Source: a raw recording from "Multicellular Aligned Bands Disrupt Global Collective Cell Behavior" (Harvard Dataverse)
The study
The authors confine primary pig aortic valve interstitial cells to microcontact-printed circular collagen islands, nominally 400 µm across, on polyacrylamide gels of about 20 kPa, and follow how the cell groups organise over days in culture. The cell type is inferred from the paper; the files are unlabelled.

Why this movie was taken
It is one of several islands imaged daily with calcium depleted by 1 mM EDTA from 24 or 48 h after seeding. Here EDTA is present from 48 h to the end, inferred to be added just after frame 2, so frames 1-2 are before and frames 3-4 after. Calcium is needed for cadherin-based cell-cell adhesion. Single panel, 20x phase contrast (grey), no fluorescent marker; 0.70 µm per pixel, field 694 µm. Four frames: culture day 1 (0.0 h, about 24 h after seeding), day 2 (23.9 h), day 3 (47.1 h), day 4 (70.8 h). Single cells cannot be followed between frames. Focus, contrast and position vary between visits; frames are binned 2x2, background-flattened and not registered. There is no untreated island in this file.

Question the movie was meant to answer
How do cell coverage, shape and arrangement on the island change over days 1-4, and does anything differ after calcium depletion?

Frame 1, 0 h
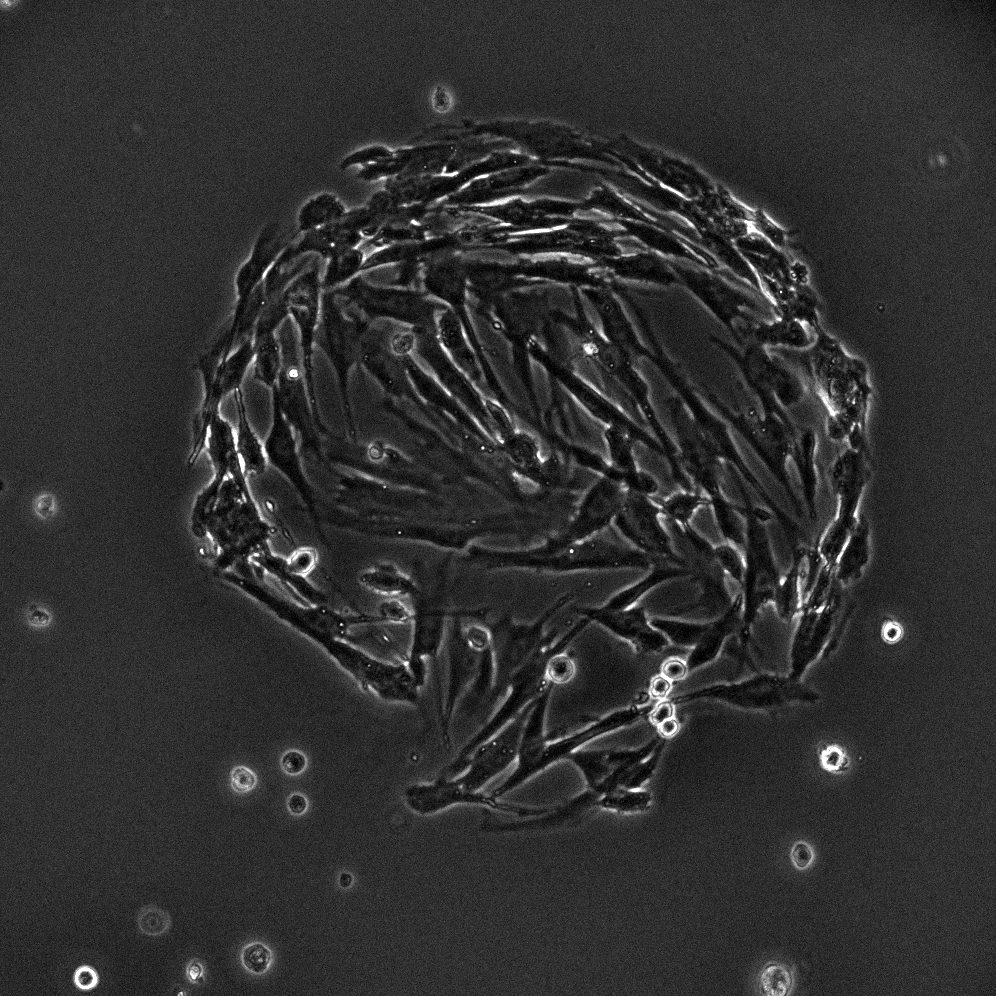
Valve interstitial cells are the fibroblast-like cells that maintain the aortic leaflet's matrix, and in culture they readily become contractile, myofibroblast-like cells. Here they grip printed collagen through integrins, pull on a gel of about 20 kPa with actomyosin, and can join neighbours through calcium-dependent cadherins. Bare polyacrylamide offers no foothold, so the collagen edge confines the group. The experiment asks whether its organisation needs those junctions. EDTA comes only after the next frame, so this is a baseline, with the caveat that chelation can also weaken integrins, which need divalent cations.

One day after seeding, the cells have attached, spread and elongated into spindles, but they have not filled the island. Those at the margin lie along the boundary, stacked several deep on one side and thinning to a single file or breaking open elsewhere. In the upper interior, neighbours already share an oblique direction that meets the rim at an angle, with bare collagen between them. In the lower interior, where more collagen is empty, the cells point in mixed directions and share no axis yet. Edge guidance therefore seems strongest at the perimeter, while interior cells probably align by local contact where they are close enough to touch. Phase contrast cannot show whether touching cells have cadherin junctions. Rounded cells on the surrounding gel have failed to spread, as expected without ligand; the few rounded ones over the island could be loosely attached, dying or dividing.

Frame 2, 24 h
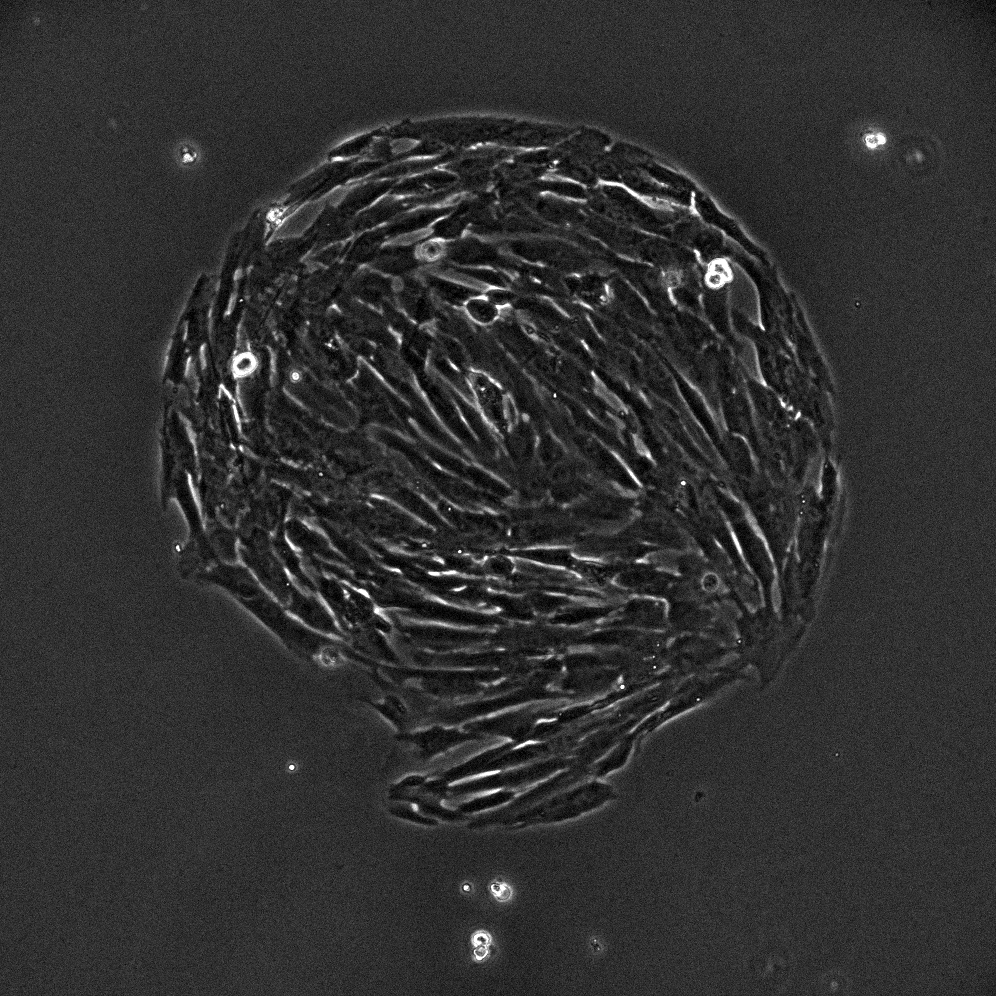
The valve cells have turned a loose network into an almost continuous sheet, with calcium still available. Much of the collagen left bare on day 1 is now covered, and only slits and small pockets remain between closely packed spindles. Division, migration inward and further spreading could each contribute; daily frames cannot separate them.

Crowding probably promotes alignment, because elongated cells pack best side by side. The gain is greatest in the lower interior: cells that pointed in mixed directions a day ago now share a crosswise axis. The upper interior was already ordered and keeps its oblique direction, and the edge-parallel cells still form a band roughly 75 µm deep across the top and flanks, so filling has built on the earlier order. The two interior domains converge near the lower margin, at a corner where a bare pocket is now covered by a thin, flattened cell. Cadherins could help couple the domains, but packing alone could do this.

The notches flanking the lower lobe persist despite crowding, so the open margin noted earlier may reflect missing collagen or cells bridging under tension, rather than too few cells. Most rounded cells on the gel are gone, consistent with weak attachment.

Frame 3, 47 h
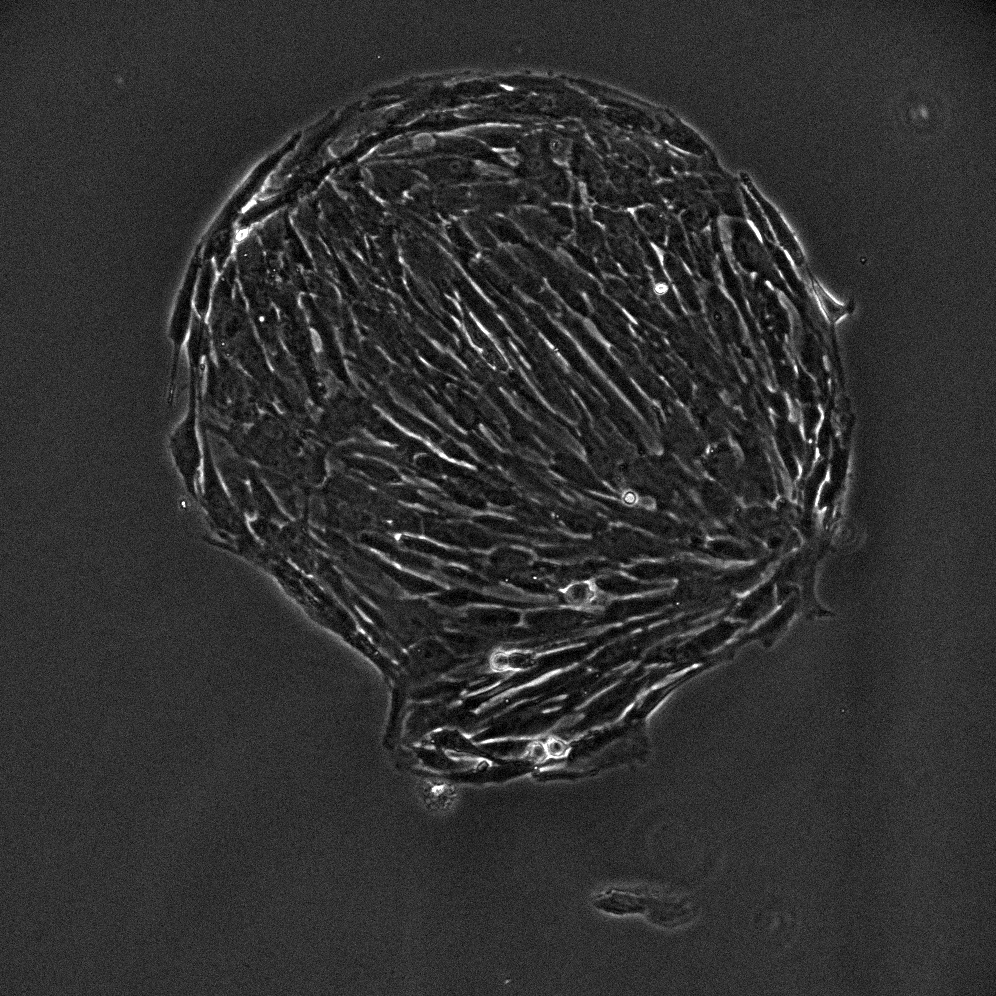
About a day into calcium depletion, the valve cells still hold together as a continuous, spread sheet. They have not rounded up or scattered, and the island keeps its overall footprint, so integrin anchorage evidently survives. Most of the remaining pockets have closed. The interior spindles look slimmer and more closely packed, and their oblique order now runs as a longer, more coherent domain that bends gradually into the crosswise cells below. Both still converge at the lower margin, beside the lobe.

This domain has also spread outward. The edge-parallel band across the top and flanks has thinned from roughly 75 to 40 µm, as oblique cells reach closer to the rim, while the outermost cells still follow the edge closely. Edge guidance and interior order thus compete for the same cells, and over this day the interior axis gained ground. Interior alignment has therefore persisted and probably strengthened, which fits crowding and contact guidance more than a strict need for cadherins. However, 1 mM EDTA may leave some free calcium in ordinary medium, and without an untreated island a slowed or altered response would go unnoticed.

The notches beside the lobe remain, lined by smooth, edge-parallel cells, so missing collagen or tension-bearing bridges both stay plausible. A few marginal cells project outward at one flank, and beside the convergence the margin has become indented, with a thin process left at its corner. Local retraction, weakened adhesion or simple rearrangement could each explain this.

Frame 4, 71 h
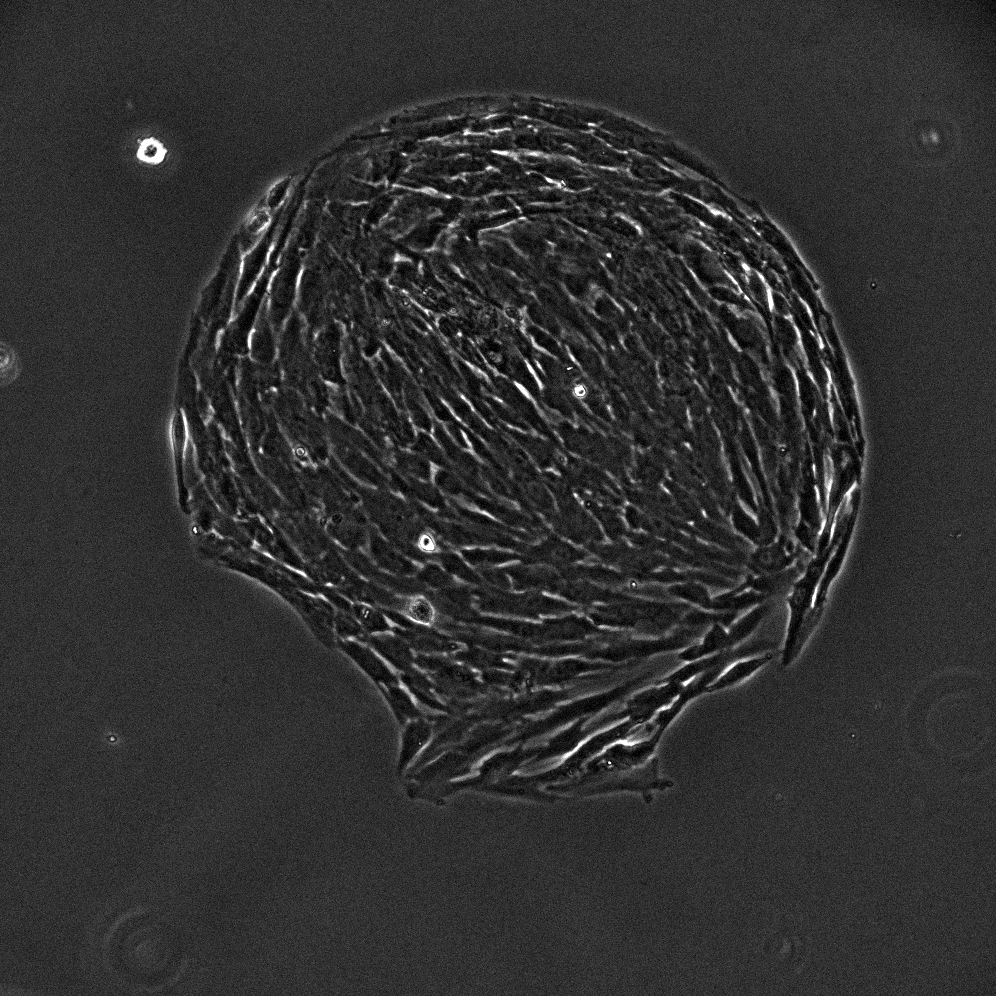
After about two days in EDTA, the valve cells still form a dense, anchored sheet, so prolonged chelation has not dispersed them or stripped them from collagen. The edge-parallel band has recovered: across the top and along both flanks it is again about 80 µm deep, twice its depth a day earlier but close to its depth before EDTA. Cells near the rim have thus rejoined the edge direction, so the shift toward the oblique interior was reversible and this is not new thickening beyond the starting state. The oblique interior persists, bending into the crosswise cells below and converging at the same marginal site, although individual spindles look shorter and less distinct. Continued crowding, perhaps with cells overlapping, could explain that; focus may also blur interior borders.

Beside that convergence, the margin has rearranged. A spindle now lies along the rim where it was indented a day earlier, while a cleft roughly 15 by 35 µm, flanked by tapered cells, has opened just inside, where cells had been spread. Bare collagen also showed at this spot on day 1, so it has gone from open to covered and open again. Contractile pull on weakened junctions could have reopened it, but so could local retraction, weakened integrin grip or ordinary movement of edge cells. The outward projections seen on the flank at 47 h no longer stand out, so they were not the start of scattering. Order thus outlasts calcium depletion here, but without an untreated island, the cleft cannot be attributed to EDTA.

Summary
Valve interstitial cells grip printed collagen, pull on the gel and align with neighbours and with the island's edge. Bare gel beyond the collagen offers no foothold. At 0 h, edge-parallel spindles lined much of the perimeter and the upper interior already favoured an oblique direction, while the sparser lower interior had no common axis. By 24 h, still with calcium, the cells had covered nearly all the collagen and the lower cells had formed a crosswise domain, converging with the oblique one at the lower margin. Division, migration and spreading could each have contributed. At 47 h, about a day after the inferred EDTA addition, the sheet remained anchored and the oblique domain was more coherent and had spread outward, thinning the edge-parallel band from roughly 75 to 40 µm. At 71 h that band was again about 80 µm deep, interior cells looked less distinct, and a small cleft had opened beside the convergence. The main disc stayed about 470–480 µm wide and fixed to the gel throughout, so the cells neither scattered nor drew inward as a whole.

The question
The movie answers this partly. Coverage and arrangement are clear: cells fill most of the bare collagen between 0 and 24 h, then keep edge-parallel and oblique order through 71 h, with the boundary between the two shifting inward and outward. Shape is less certain, because slimmer spindles at 47 h and shorter-looking ones at 71 h could reflect crowding, overlap or focus. After EDTA there is no dispersal or lasting loss of order; the local disruptions are the band's temporary thinning, the margin indented at 47 h and the cleft at 71 h. None can be assigned to EDTA without an untreated island, and neither free calcium nor junction loss was measured.

Other islands of the dataset show that this outcome is not general. Two islands given EDTA at 24 h loosened into spread, largely separate spindles by day 4, as expected if junctions fail while integrin grip lasts. Among three others given EDTA at 48 h, one stayed covered and two pulled away from much of their collagen, although gaps had opened in both before the chelator. In rat fibroblasts, the chelator EGTA likewise reduced cadherin adhesion without changing single-cell traction, and edge cells then lay more parallel to the boundary (PMC8478414). A dense sheet formed before depletion may resist dispersal, but so few islands cannot separate timing from density.

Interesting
1. The oblique direction present at 0 h persists to 71 h, so early contacts may set an axis that later cells inherit. I am fairly confident of the persistence, but not of the cause. Tracking labelled cells from seeding, across many islands, would test it.

2. Cells converge at a similar marginal site from 24 h on, and the cleft opens beside it, where collagen was also bare at 0 h. Spindle cells confined in discs form two reproducible orientation defects (PMC8767198); this may be one, and it could concentrate tension. The convergence is clear, the mechanical link speculative. Orientation mapping, traction microscopy and myosin inhibition, with and without EDTA, would test it.

3. The notches beside the lower lobe persist, lined by edge-parallel cells. They could trace missing collagen, or cells bridging under tension and perhaps holding it with weakened cadherins. I cannot choose between these. Fluorescent collagen would reveal the print, and laser cutting of the notch cells would show whether they recoil.

